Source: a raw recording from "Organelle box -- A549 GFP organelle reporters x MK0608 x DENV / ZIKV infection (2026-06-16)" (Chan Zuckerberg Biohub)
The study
Live A549 human lung adenocarcinoma cells carry one GFP organelle marker and one mCherry virus reporter. Wells are uninfected or infected, with MK-0608 (an inhibitor of viral genome replication) or DMSO (vehicle). With this marker the collection has four conditions: uninfected or Zika virus, each with DMSO or 30 µM MK-0608.

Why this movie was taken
It is one of 16 fields of the Zika virus + DMSO condition (well C6); fields may overlap and are not independent replicates. Nobody chose it for what it shows. Top left: GFP-G3BP1 (stress-granule marker), maximum projection that may not span the cells' whole depth. Top right: label-free phase, one plane. Bottom left: mCherry pAL17, a ZIKV translocation sensor; from general knowledge, such sensors are anchored in the endoplasmic reticulum and move into the nucleus if the viral protease cuts them. Bottom right: merge, GFP green, mCherry magenta. Spinning-disk confocal, 0.353 µm per pixel. Four frames, at 0, 6, 12 and 18 h after the first; filming began a few hours after virus was added, dose not given. Fixed contrast, gamma 0.7; bright parts can saturate. No bleaching, drift or focus correction. Cells can move, divide or detach unseen between frames.

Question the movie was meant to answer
Do the distributions of G3BP1 and the Zika sensor, or the cells' appearance, change over 18 h, and if so when and in which cells?

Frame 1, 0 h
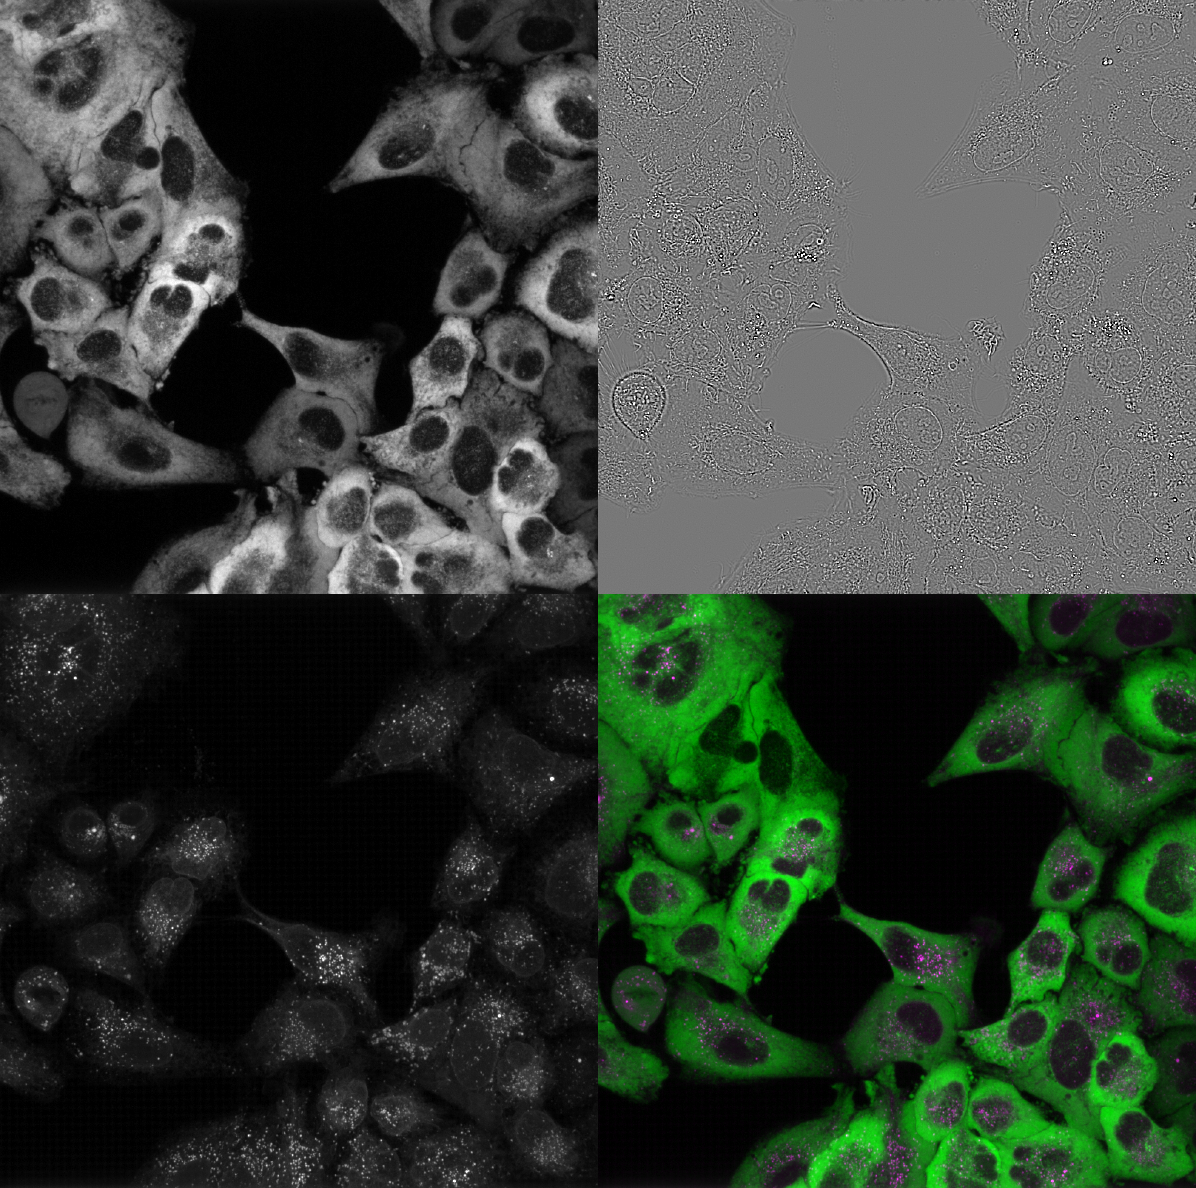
These A549 lung carcinoma cells form a patchy epithelial sheet and carry two readouts of Zika infection. G3BP1 is an RNA-binding protein that normally stays dispersed in the cytosol. When translation initiation stalls, it condenses with untranslated mRNA into stress granules; in other work, flaviviruses often blunt this response. The pAL17 sensor should sit on the ER, where Zika makes and cleaves its polyprotein, until the viral protease releases its mCherry to enter the nucleus. With DMSO alone, replication is not drug-blocked, so the test is which cells accumulate enough protease to switch the sensor, and whether G3BP1 condenses.

A few hours after virus addition, neither response is evident. G3BP1 fills the cytoplasm smoothly and is largely excluded from nuclei, without clear granules; its differing brightness between neighbours probably reflects reporter expression and cell thickness. The sensor outlines the nuclear rim and cytoplasm, consistent with ER. Nuclei carry only a faint haze, typically about as bright as the nearby cytoplasm and no stronger than in uninfected wells, so it does not report cleavage. The bright perinuclear puncta are probably mCherry in lysosomes or aggregates. Most cells are spread and attached, several with lobed or multiple nuclei. One rounded cell is probably in metaphase: a bar across its middle excludes both G3BP1 and the sensor, as condensed chromosomes would. Unswitched sensor does not mean uninfected: virus may have entered without yet making enough protease.

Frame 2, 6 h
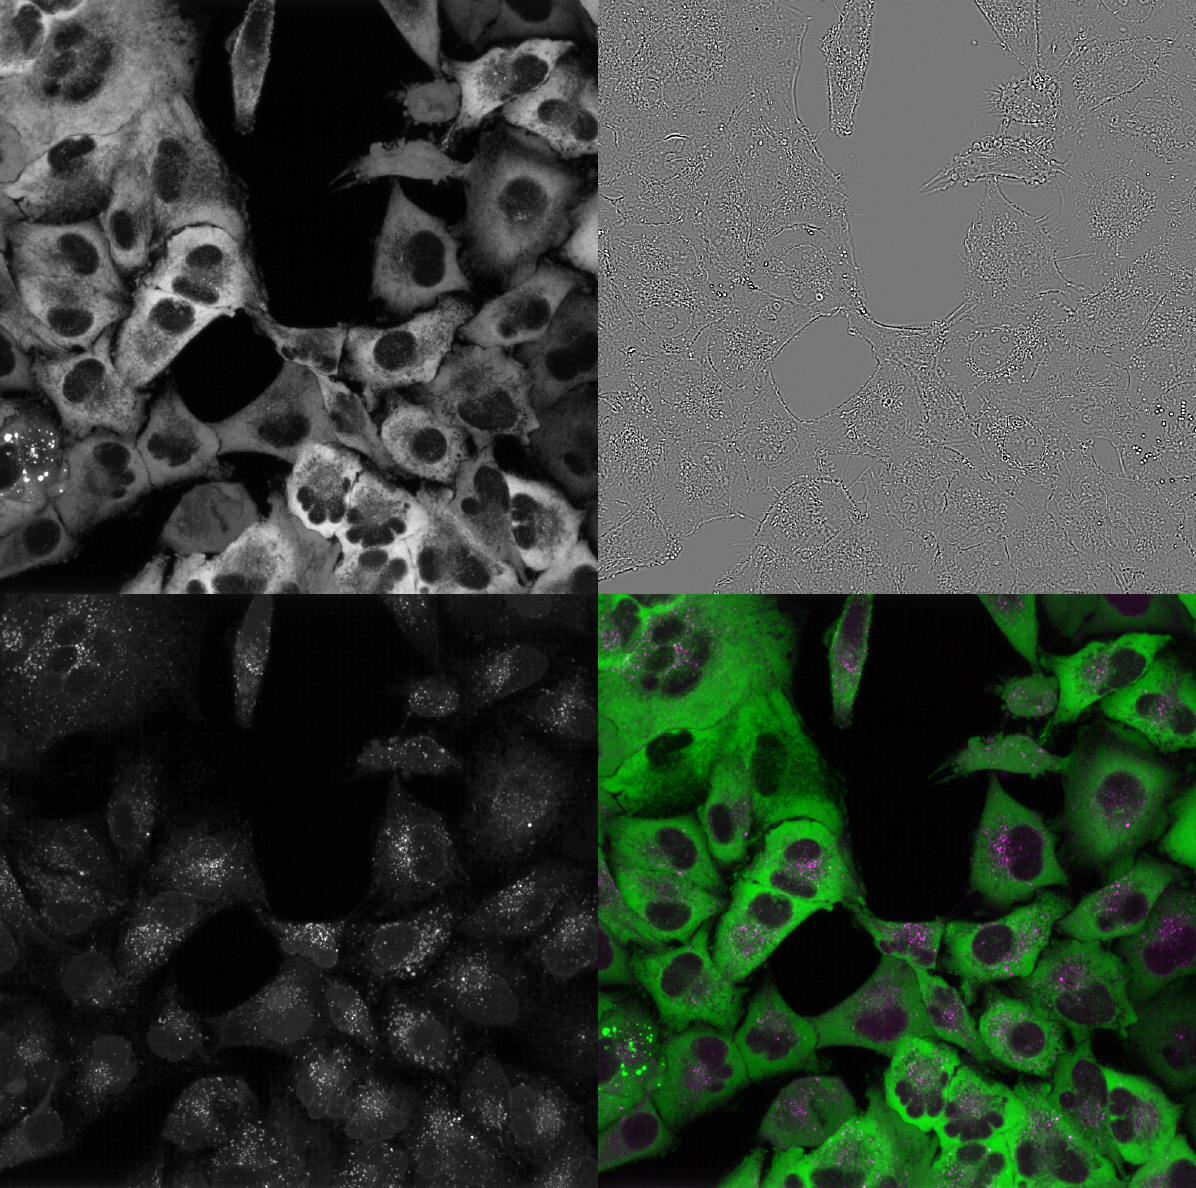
The virus has at most begun to switch the sensor. A few nuclei, clearest in a lobed cell beside the smaller gap, hold weak, even mCherry that stands out from thin cytoplasm, as expected if protease has begun freeing the reporter from the ER. Across the field, though, nuclei remain about as bright as the cytoplasm around them, and uninfected cells at this time show the same spread of faint nuclear haze. Early cleavage in a few cells is therefore possible but not established. The perinuclear puncta persist and still do not report cleavage.

G3BP1 condenses brightly in only one cell, at the left edge of the sheet, probably as stress granules; sensing of viral RNA through PKR could stall its translation, but unrelated stress is possible. The few cells with the most even nuclear mCherry keep G3BP1 diffuse.

The sheet remains motile, attached and dividing. One rounded cell shows a G3BP1-free bar resembling a metaphase plate. Across the large gap, two compact, spiky cells lack a clear G3BP1-free nucleus and may be a pair still respreading after division, though retraction from stress is possible. Deeply lobed nuclei are prominent in neighbouring cells, but lobing predates any sensor change and cannot be credited to Zika.

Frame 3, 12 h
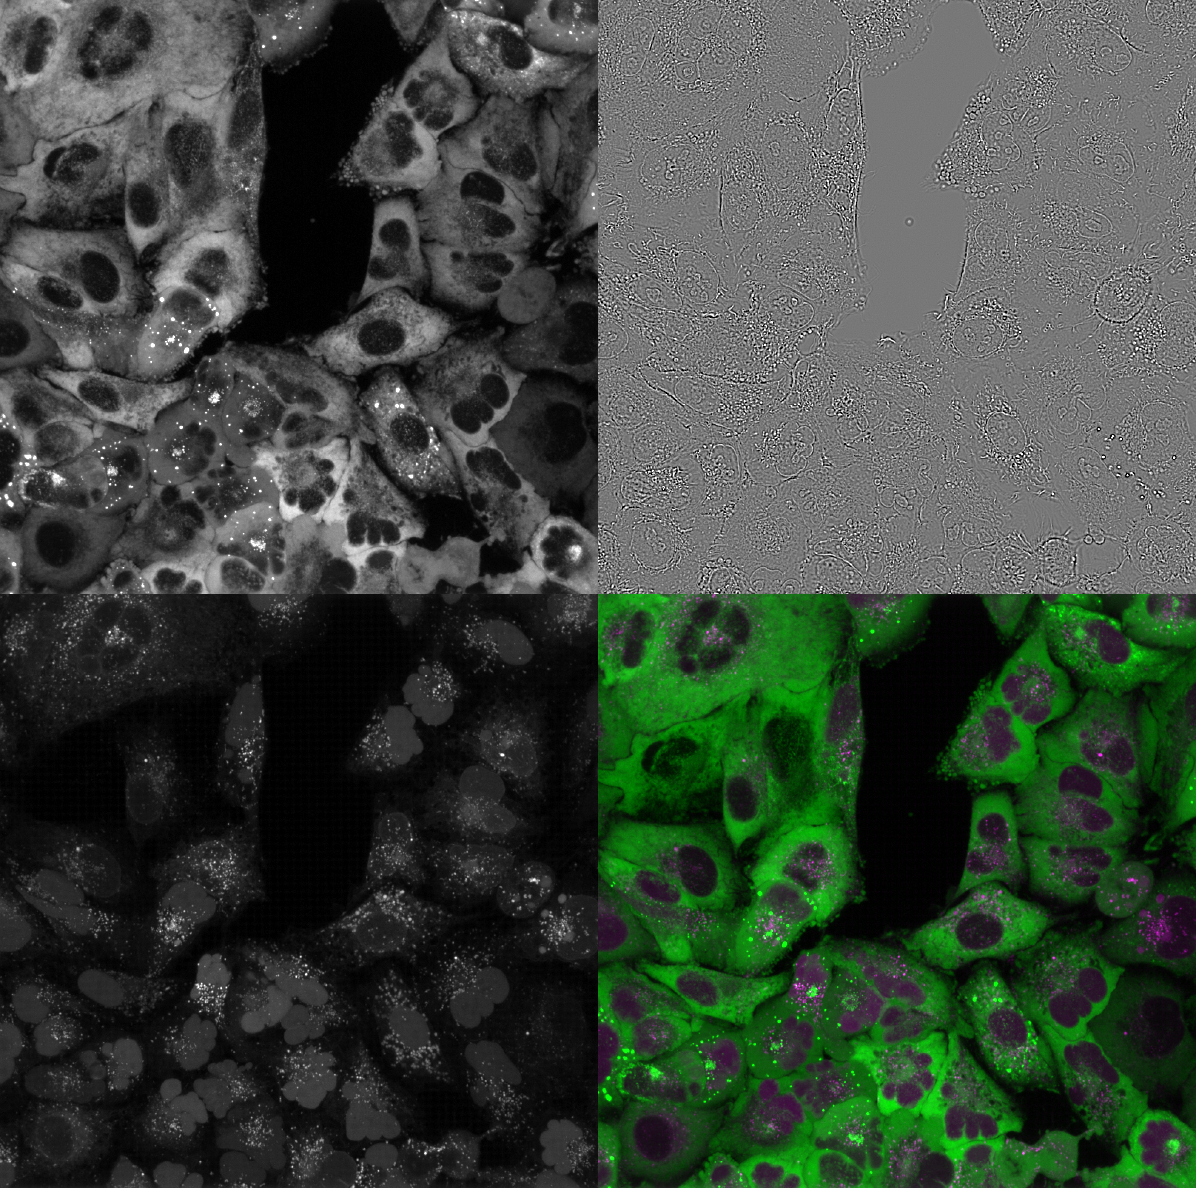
Zika protease activity is now clear in about half of the measurable cells. Many nuclei hold even mCherry several times brighter than the surrounding cytoplasm, especially in the crowded lower sheet and the lobed cells beside the gap; uninfected nuclei stay near cytoplasmic level. The large cells at upper left keep dark nuclei, so they are uninfected, slower, or express little sensor.

G3BP1 now condenses in a cluster of lower-left cells and a few others, and bright granules are over four times as dense as at 6 h. One cell beside the gap, smooth at 6 h without clear nuclear enrichment, now has both granules and a sensor-filled nucleus. Viral RNA sensing through PKR could explain this, but many switched cells remain diffuse, so granules are neither universal nor required. In several cells G3BP1 also gathers beside or between nuclear lobes. In other work, Zika builds an ER-derived compartment beside the nucleus [PMC13517270] and G3BP1 co-purifies with its replication complexes [PMC6613768]; without an ER or viral marker, that link is a guess.

Many nuclei are deeply lobed, but lobed nuclei are also common in uninfected wells, so this is not a clear Zika effect. The cells still migrate, leaving only a slit of the smaller gap. Rounded cells without interphase nuclei, including a joined pair in the lower sheet, suggest that division continues, with no widespread detachment.

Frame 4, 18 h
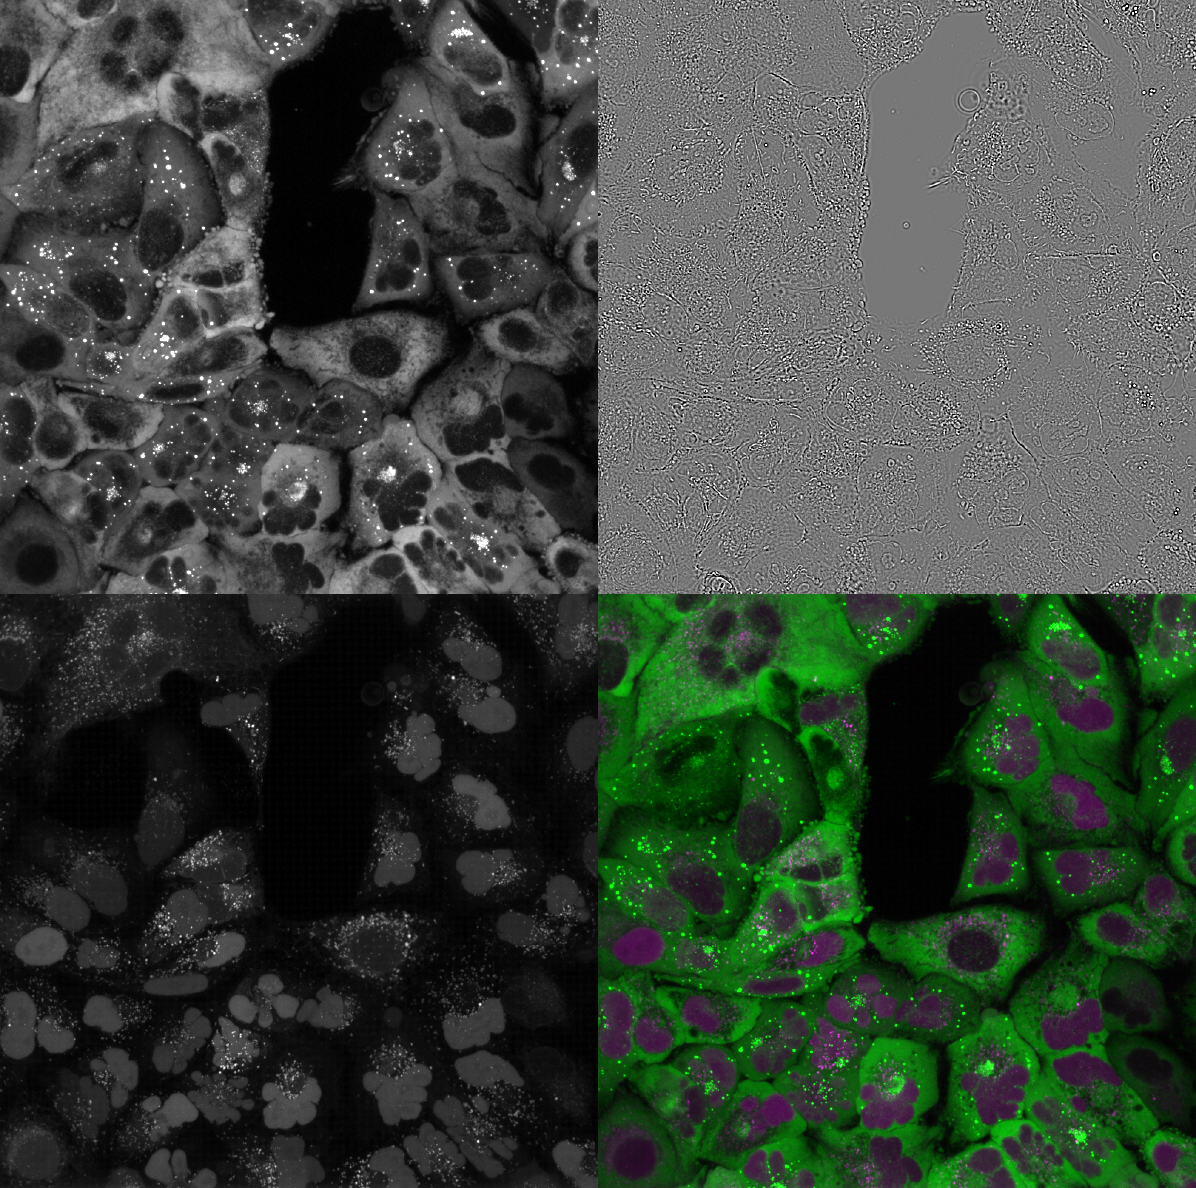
Stress-granule assembly is catching up with the protease switch: bright granules are more than twice as dense as at 12 h, and granule-bearing cells are now about as common as switched ones. In one lobed cell right of the large gap and two in the crowded lower sheet, apparent counterparts at 12 h had sensor-filled nuclei but diffuse G3BP1, suggesting that protease activity came first. Two other cells right of the gap gained nuclear mCherry and granules within this same interval, and a strongly switched multilobed neighbour still has none. In other A549 work, Zika causes PKR-dependent eIF2α phosphorylation mostly after 12 h of infection, peaking at 24 h [PMC10653888]; the same response could nucleate these late granules. Zika may blunt this response, but does not abolish it here.

G3BP1 forms scattered cytoplasmic granules and denser clusters in nuclear clefts. G3BP1 outside the granules is dimmer, about a fifth below its 0 h level across the field. Uninfected wells did not dim, so bleaching is unlikely; it may be drawn into granules or less may be made.

One upper-left cell has granules but almost no mCherry anywhere, so its dark nucleus probably reflects missing sensor rather than absent infection. The broad cell below the gap and the multilobed cell at upper left keep G3BP1 smooth and nuclei without clear sensor enrichment. Most cells remain attached, so widespread lysis has not begun.

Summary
Zika makes its polyprotein on the ER. Viral protease should cut the ER-anchored pAL17 sensor there, freeing mCherry to enter nuclei. G3BP1 separately reports whether stalled mRNAs are being gathered into stress granules. At 0 h, neither readout had changed: nuclei carried only the faint sensor haze seen in uninfected cells, and G3BP1 was smooth. At 6 h, a few nuclei may have begun to switch, but the field was not separable from uninfected wells; one cell at the edge of the sheet had bright G3BP1 granules. By 12 h, the sensor filled about half of the measured nuclei, especially in the crowded lower sheet, and granules appeared in a lower-left cluster and a few other cells. By 18 h, nuclear mCherry was stronger and granules had more than doubled in density, including in some cells whose sensor had apparently switched earlier. PKR sensing of viral RNA could explain this lag and does phosphorylate eIF2α late in Zika-infected A549 cells [PMC10653888], but PKR was not measured here. Through all this the cells kept migrating, nearly closed the smaller gap by 12 h, and mostly stayed attached; some appeared to be dividing at least until then.

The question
Largely answered. Both distributions clearly change: sensor translocation is possible in a few cells at 6 h and unmistakable by 12 h, while granules are rare at 6 h, clustered at 12 h and common at 18 h. The response is uneven: the broad cell below the gap and the multilobed upper-left cell lack clear switching or granules even at 18 h. Two uninfected DMSO fields show neither change through 18 h, and a second field of this well repeats both, so infection is the likely cause. In two infected fields with MK-0608, nuclear sensor still rises by 18 h, but less brightly, and granules are about four to six times sparser, which fits a dependence on replication without proving it; each condition sampled here is one well. G3BP1 dims only slightly or not at all with the drug and not in uninfected cells. Lobed nuclei are also common without virus, so a Zika effect on nuclear shape is not shown, and there is no widespread detachment. Frames six hours apart make cell identity uncertain and blur the order of events within cells.

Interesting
1. Lobed nuclei often surround dense G3BP1 clusters at 12 and 18 h. Zika's ER-derived replication compartment forms beside the nucleus in other work [PMC13517270], but lobing was present at 0 h and in uninfected cells, so virus may simply use existing clefts; confidence is low to moderate. Staining for double-stranded RNA, ER and lamin, with uninfected controls, would test this.

2. Granules sometimes follow sensor entry, as in one lobed cell right of the gap and two in the lower sheet; other cells gained both within one interval. Host sensing may need viral RNA to build up, or viral suppression may weaken. Confidence is moderate for the order across the field, lower within single cells, and low for the cause. Tracking every 15–30 minutes, with PKR knockout and phospho-eIF2α staining, would separate these.

3. An upper-left cell with almost no mCherry forms granules at 18 h. It may be infected but sensor-poor, or stressed by its neighbours; the observation is fairly secure, the cause unknown. It suggests granules do not require high sensor expression. Staining for viral NS3 or RNA would decide whether it is infected.

